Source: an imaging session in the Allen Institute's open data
# A visual cortex that is busier for a blank screen than for large gratings

Drifting stripes are the standard way to make visual cortex fire. In this mouse they mostly made it stop. Of 189 active excitatory neurons in the upper layers of primary visual cortex, 110 fell quiet when a large grating appeared and resumed when the screen returned to grey. Only 41 did the expected thing.

The silenced cells were far from blind. Some were driven by small patches, but at the wrong place for their position in the cortical map. Others, during the blank interval, signalled which grating had just vanished. The mouse, which had no task, reacted too: it braked for fast gratings, and braked harder as the hour went on.

## The circuit and the experiment

Layer 2/3 pyramidal cells receive visual drive from layer 4 and the thalamus, combine it with sideways input from other columns and feedback from higher areas, and pass the result to the rest of cortex. Local inhibition is strong. Somatostatin interneurons pool activity over a wide area and inhibit the pyramidal cells. VIP interneurons inhibit the somatostatin cells and become active during running. A stimulus therefore both excites and inhibits a pyramidal cell, and either can win.

The animal was a 110-day-old male carrying the calcium indicator GCaMP6f in Cux2-lineage excitatory neurons. A two-photon microscope in the Allen Institute's OpenScope programme imaged four sites, each 400 µm across, about 9.5 times a second. Each site was seen at two depths: 130–140 µm (86 active cells) and 242–264 µm (103). The mouse was head-fixed on a disc and ran about half the time.

For ten minutes, small grating patches flashed at 81 positions. Then came 56 minutes of large, 80%-contrast gratings, each lasting one second and followed by 1.25 seconds of grey (the size and the grey are assumed from the standard protocol). There were 100 kinds, shown 15 times each, combining four orientations, each drifting one way, five stripe widths (0.02–0.32 cycles per degree) and five temporal frequencies (1–15 Hz).

"Activity" below means firing inferred from calcium signals, and the "grey level" is activity in the gaps between gratings. All measurements come from this one session. Interneurons were not labelled and no eye measurements were available, so every mechanism is an interpretation.

## 1. Large gratings silence more cells than they excite

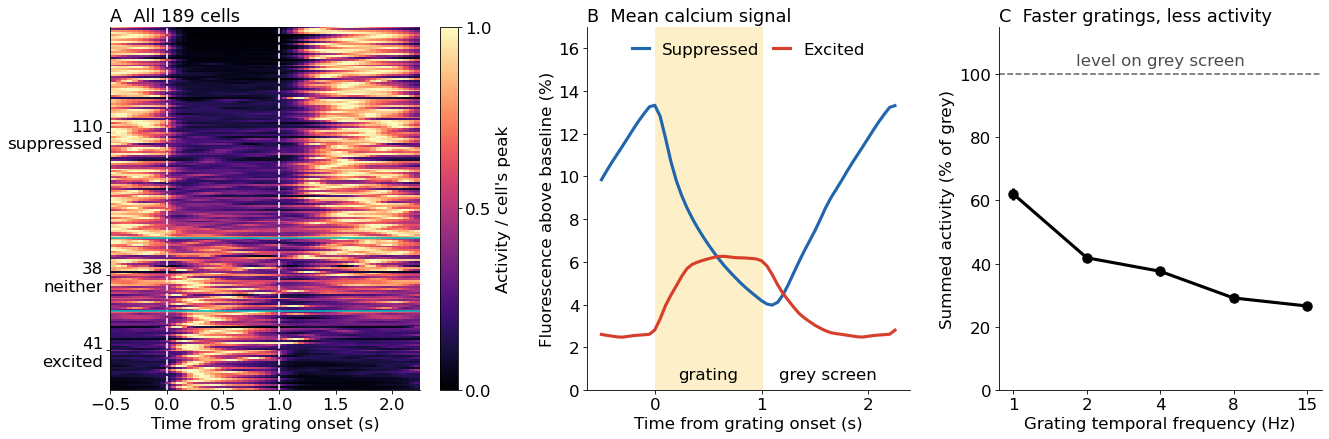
*A: each row is one cell's average activity, with the grating between the dashed lines. B: the two groups move in opposite directions. C: summed activity stays below its grey-screen level at every temporal frequency.*

Averaged over all gratings, 58% of the cells were suppressed and 22% excited. The median suppressed cell dropped to 24% of its grey-screen activity. Summed activity, half of which came from about 20 cells, fell to 39%, or to 62% if busy and quiet cells are given equal weight. None of the 100 gratings lifted the sum above its grey level, whereas during the small patches it stayed near that level. Faster gratings cut deeper, leaving 62% at 1 Hz and 27% at 15 Hz. Few suppressed cells were simply waiting for the right grating: only 10 of the 110 were reliably excited even by their best one.

Silence came quickly and lifted slowly. The suppressed cells' fluorescence was falling within about 0.1 s of grating onset. After the grating ended, the median cell took 0.35 s to get halfway back, with most between 0.2 and 0.65 s. Early and late cells kept their order across separate sets of trials (rank correlation 0.63).

A clock error could produce such an inverted picture, but selectivity for grating identity and patch position began at the recorded onsets. Suppression was present when the mouse stood still (summed activity 33% of grey) and when it ran (51%). It appeared in uncorrected fluorescence. After the local background glow was subtracted in full, suppressed cells still outnumbered excited ones, 89 to 48. Nor was the grey-screen activity just a brief rebound. In the minute after the last grating, spent mostly running, the median suppressed cell stayed 3.8 times as active as it had been during gratings.

This is unusual. Millman and colleagues (eLife, 2020) found suppression by high-contrast gratings to be common in VIP interneurons but rare in excitatory lines, including Cux2, and noted that classical studies put "suppressed-by-contrast" cells at 1–5%. Their criterion was stricter, however, and they used only 1 Hz gratings, which suppressed about a third of the cells here. They did find that layer 2/3 pyramidal cells respond more to low contrast than to high, and that somatostatin cells do the opposite. A plausible mechanism here is a strong form of that arrangement, in which a large, high-contrast pattern recruits more inhibition than excitation in most cells.

The 58% should not be taken as a figure for layer 2/3 in general. Active cells were sparse, 15–36 per plane, and imaging favours cells with ongoing activity, which are the ones that can be seen to stop. Suppression was found in 77% of the brightest third of cells and 48% of the dimmest third. Planes also differed, and in one of the eight the excited cells outweighed the rest.

## 2. Suppressed cells can be excited from beside their place in the map

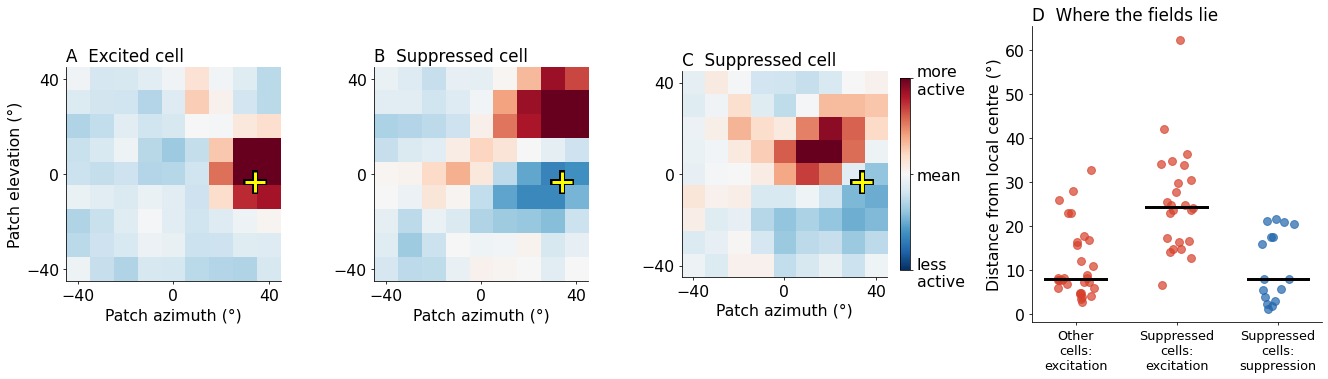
*A–C: responses to small patches in three cells from one plane, named by their response to large gratings. The cross marks the point in visual space that this site represents. D: distance of each cell's field from its own site's point; bars are medians.*

Neighbouring neurons in visual cortex normally look at nearly the same point in space. The cells that were not suppressed mostly obeyed this rule. Thirty had a clear excitatory receptive field, a median of 8° from the centre defined by their neighbours. The four sites' centres, each resting on 5–11 cells, spanned about 70° of azimuth.

The suppressed cells broke the rule. Twenty-four had a clear excitatory field, and it lay a median of 24° from the local centre. Sixteen had a field in which a patch reduced their activity, to about a fifth of its average, and those fields lay only 8° from the centre. Seven cells had both kinds. Across all 110 suppressed cells, a patch at the local centre lowered the median cell to 56% of its average, where chance would give 78–99%.

In the 24 cells with excitatory fields, the best patch raised activity to a median of 3.3 times the grey level. A large grating of the same stripe width and temporal frequency, shown later in the session, evoked about 2% of the patch response.

Noisy maps are an unlikely explanation. Among cells whose field appeared in the same place in both halves of the trials, the offsets were 24° for suppressed cells and 6° for the others. With the centre taken instead from the neuropil, the surrounding mesh of axons and dendrites, they were 21° and 9° (11° for the suppressive fields), and the difference held at three of the four sites. Still, most suppressed cells had no clear field of either kind.

These cells behave as though they prefer a blank centre with pattern nearby. That partly resembles the "inverse" receptive fields described in layer 2/3 by Keller, Roth and Scanziani (Nature, 2020), which depend on feedback from higher visual areas, although their cells were also excited by a central patch. A reasonable guess is that local input mainly inhibits the present cells, while lateral or feedback input excites them. A large grating always covers the centre, so inhibition wins. The same wiring might explain their activity on grey, when the edges of the monitor could supply pattern outside a blank centre. Neither idea was tested here.

## 3. The blank interval carries a different code for the grating just seen

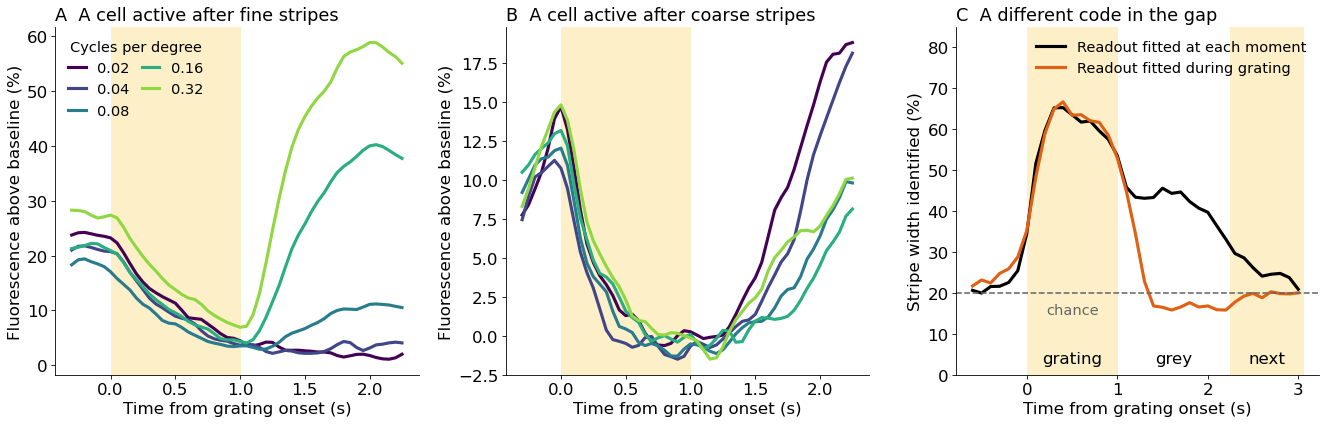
*A, B: two cells that are suppressed by all five stripe widths and tell them apart afterwards. C: how often stripe width can be read from the population on held-out trials, from brief moments that score lower than whole periods. The slight rise before onset reflects temporal blur in the inferred firing.*

In at least 55 cells, 37 of them suppressed cells, activity during the grey gap depended on which grating had preceded it. This was new firing and not leftover calcium, as the rising traces show.

The population identified stripe width on 73% of trials during the grating and on 50% during the gap, against 20% by chance. It still reached 44% late in the gap, 0.65–1.05 s after the stripes had gone. Temporal frequency also survived well, falling from 52% to 42%. Orientation survived poorly, falling from 71% to 36% against a chance level of 25%. The next grating nearly erased the trace.

The two periods used different codes. A readout fitted during the grating scored only 15% on stripe width in the gap, slightly worse than guessing. The typical cell's preferences during the grating were unrelated to its preferences afterwards (median correlation −0.01). The excited cells lost most of their information about stripe width when the grating ended, falling from 64% to 29%. The more numerous suppressed cells kept theirs, scoring 44% during the grating and 45% after it. Running did not account for the trace, since the gap still gave 41% in trials when the mouse stood still.

No memory function need be assumed. Each grating probably tires the inputs tuned to it, both excitatory and inhibitory, and leaves a particular set of cells briefly freer to fire. Inhibition that pools over orientations but is choosier about scale and speed would leave just this kind of trace. Rebound from hyperpolarisation, or eye movements evoked by the gratings, could also contribute.

## 4. Excitation is narrow, and deeper cells prefer finer stripes

Suppression was broad, but excitation was very selective. The median excited cell exceeded half its peak response for only 3 of the 100 gratings. Some cells with no net excitation also had a favourite, and in all 67 cells were reliably driven by their best grating. Of these, 37 preferred the lowest temporal frequency, 1 Hz.

Depth made no difference to suppression, which affected 58% of cells at both levels. Preferred stripe width did differ. The 29 shallow driven cells preferred 0.05 cycles per degree on average and the 38 deep ones 0.10, stripes half as wide. The difference ran the same way at all four sites (p = 0.003–0.03, depending on the measure of preference), although the shallow cells gave weaker signals and about half came from one site. Deeper cells may inherit finer detail from layer 4, while superficial cells pool more widely.

Sideways distance mattered little for preference. Driven cells in the same plane were hardly more alike in tuning than cells at different sites (correlations of 0.05 and 0.04). Trial-to-trial fluctuations were also barely shared. With stimulus and running accounted for, suppressed cells within 75 µm of each other had a mean correlation of 0.07 in the gaps, against 0.02 beyond 150 µm and 0.01 between sites. Even the close pairs fell to 0.02 when the background glow was subtracted in full, so much of their likeness may be shared light rather than shared input. The grey-screen activity therefore comes from largely independent cells. The neuropil showed no separate class of large, brief events like the epileptiform discharges reported in some mice carrying this indicator (Steinmetz and colleagues, eNeuro, 2017).

## 5. Running strengthens the excited cells, and time weakens them

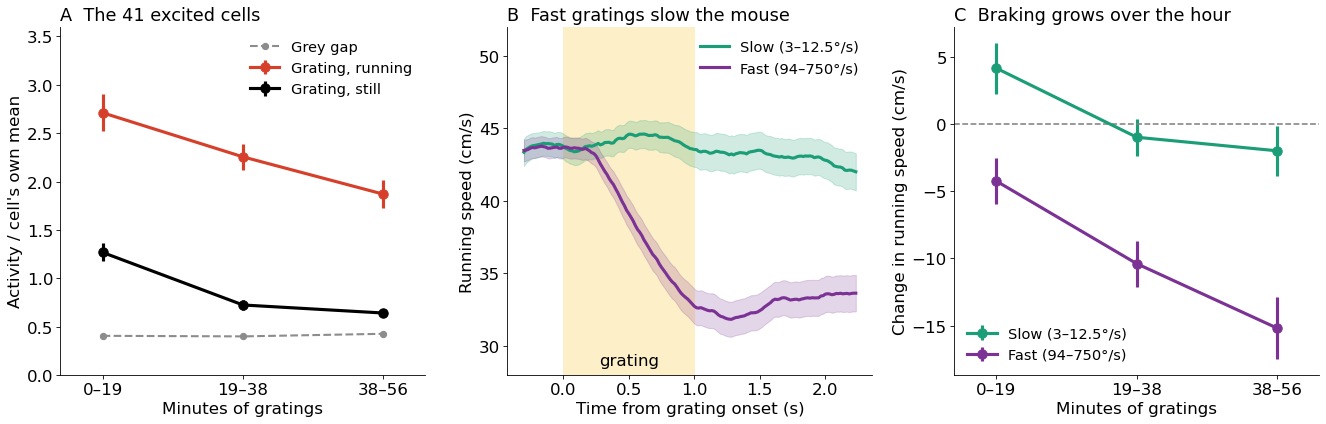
*A: grating responses of the excited cells depend on running and on time, while their grey-screen activity stays flat over the hour. B: running speed around fast and slow gratings, in trials that began above 20 cm/s. C: speed change by the end of the grating. Bars and bands are standard errors.*

Running raised the grating response in 35 of the 41 excited cells, by a median factor of about 2.7. The factor was about 1.5 in a smaller group picked for responding at rest. The same 41 cells became less active in the gaps during running, at 0.6 times their resting level, so their responses stood out more. The population identified the exact grating, out of 100, on 54% of running trials and 18% of still ones.

The suppressed cells got no such uniform boost. Running raised grey-screen activity in 29 of them and lowered it in 44. Other work has shown that locomotion weakens suppression by large stimuli (Ayaz and colleagues, Current Biology, 2013), and disinhibition through VIP cells is one proposed route. Here running amplified the cells that gratings already drove and left most of the others suppressed.

Time worked in the opposite direction. Between the first and last thirds of the gratings, with running and rest weighted equally, the median excited cell lost 36% of its response, while its grey-screen activity barely changed (up 6%). The focus probably drifted over this period, since cells that dimmed lost more and those that brightened tended to gain. Yet the 20 excited cells whose resting brightness held within 5% still lost 37%. Summed activity during gratings went from 51% of the grey level to 30%, partly because the grey level rose by about a fifth. The ratio fell in all eight planes, and in dimming and brightening cells alike.

The dominance of suppression was thus partly acquired within the session. Over the first 100 gratings, with cells weighted equally, excitation and suppression almost cancelled, although summed activity was already down to 60% of grey. Slow adaptation of excitatory inputs or growing inhibition of a familiar stimulus could cause the shift. So could declining arousal, which running captures only in part.

## 6. The mouse brakes for fast motion, and grows readier to brake

Nothing rewarded or punished the mouse, yet the gratings changed its running. When it was already moving, at about 44 cm/s, gratings drifting at 94°/s or faster slowed it by 9.8 cm/s within a second (242 trials). Intermediate speeds slowed it by 7 cm/s, and gratings at 12.5°/s or slower had no average effect (170 trials). The fast and slow traces had separated by 0.35 s. The mouse lost more than half its speed on 25% of fast trials and 6% of slow ones.

The reaction did not habituate. Slowing to fast gratings grew from 4 to 10 to 15 cm/s across the thirds of the block, from similar starting speeds. Slow gratings shifted in the same direction, from a 4 cm/s acceleration to a 2 cm/s slowing, and the difference between fast and slow did not reliably widen. Slowing during the grey gaps did not grow. The mouse thus became readier to brake for gratings in general.

The imaged cells gave little warning of these actions. Their pattern of activity in the second before a grating weakly predicted the coming change in speed, beyond what the stimulus and recent running predicted (correlation 0.16 on held-out trials). During the grating, weaker responses in the excited cells went with harder braking (about 0.2), but by then the mouse was already slowing, which could itself lower the responses. Before 38 starts from rest, neither group raised its activity. The suppressed cells gave a small burst only in the half second after the disc began to turn.

Fast gratings drove the excited cells less than slow ones did, and braking grew while those cells faded. It is therefore unlikely to be triggered by a surge of firing in these cells. A motion-sensitive route through the superior colliculus or higher visual areas is a plausible guess, though a drop in cortical output could also serve as a signal.

## What this circuit appears to do

In this mouse, the imaged layer 2/3 cells showed two intermingled kinds of response, probably the ends of a continuum. A minority reported a specific pattern at their own place in the visual field, strongly during running and less as the hour passed. A majority were more active when that place was empty, and some of them reported pattern next to it or pattern that had just left it. A large grating switched the population from the second kind of signal to the first within about a tenth of a second, and lowered its total activity in doing so. Most of these cells fired more on the grey screen, usually treated as a resting baseline, than during the stimulus meant to drive them.

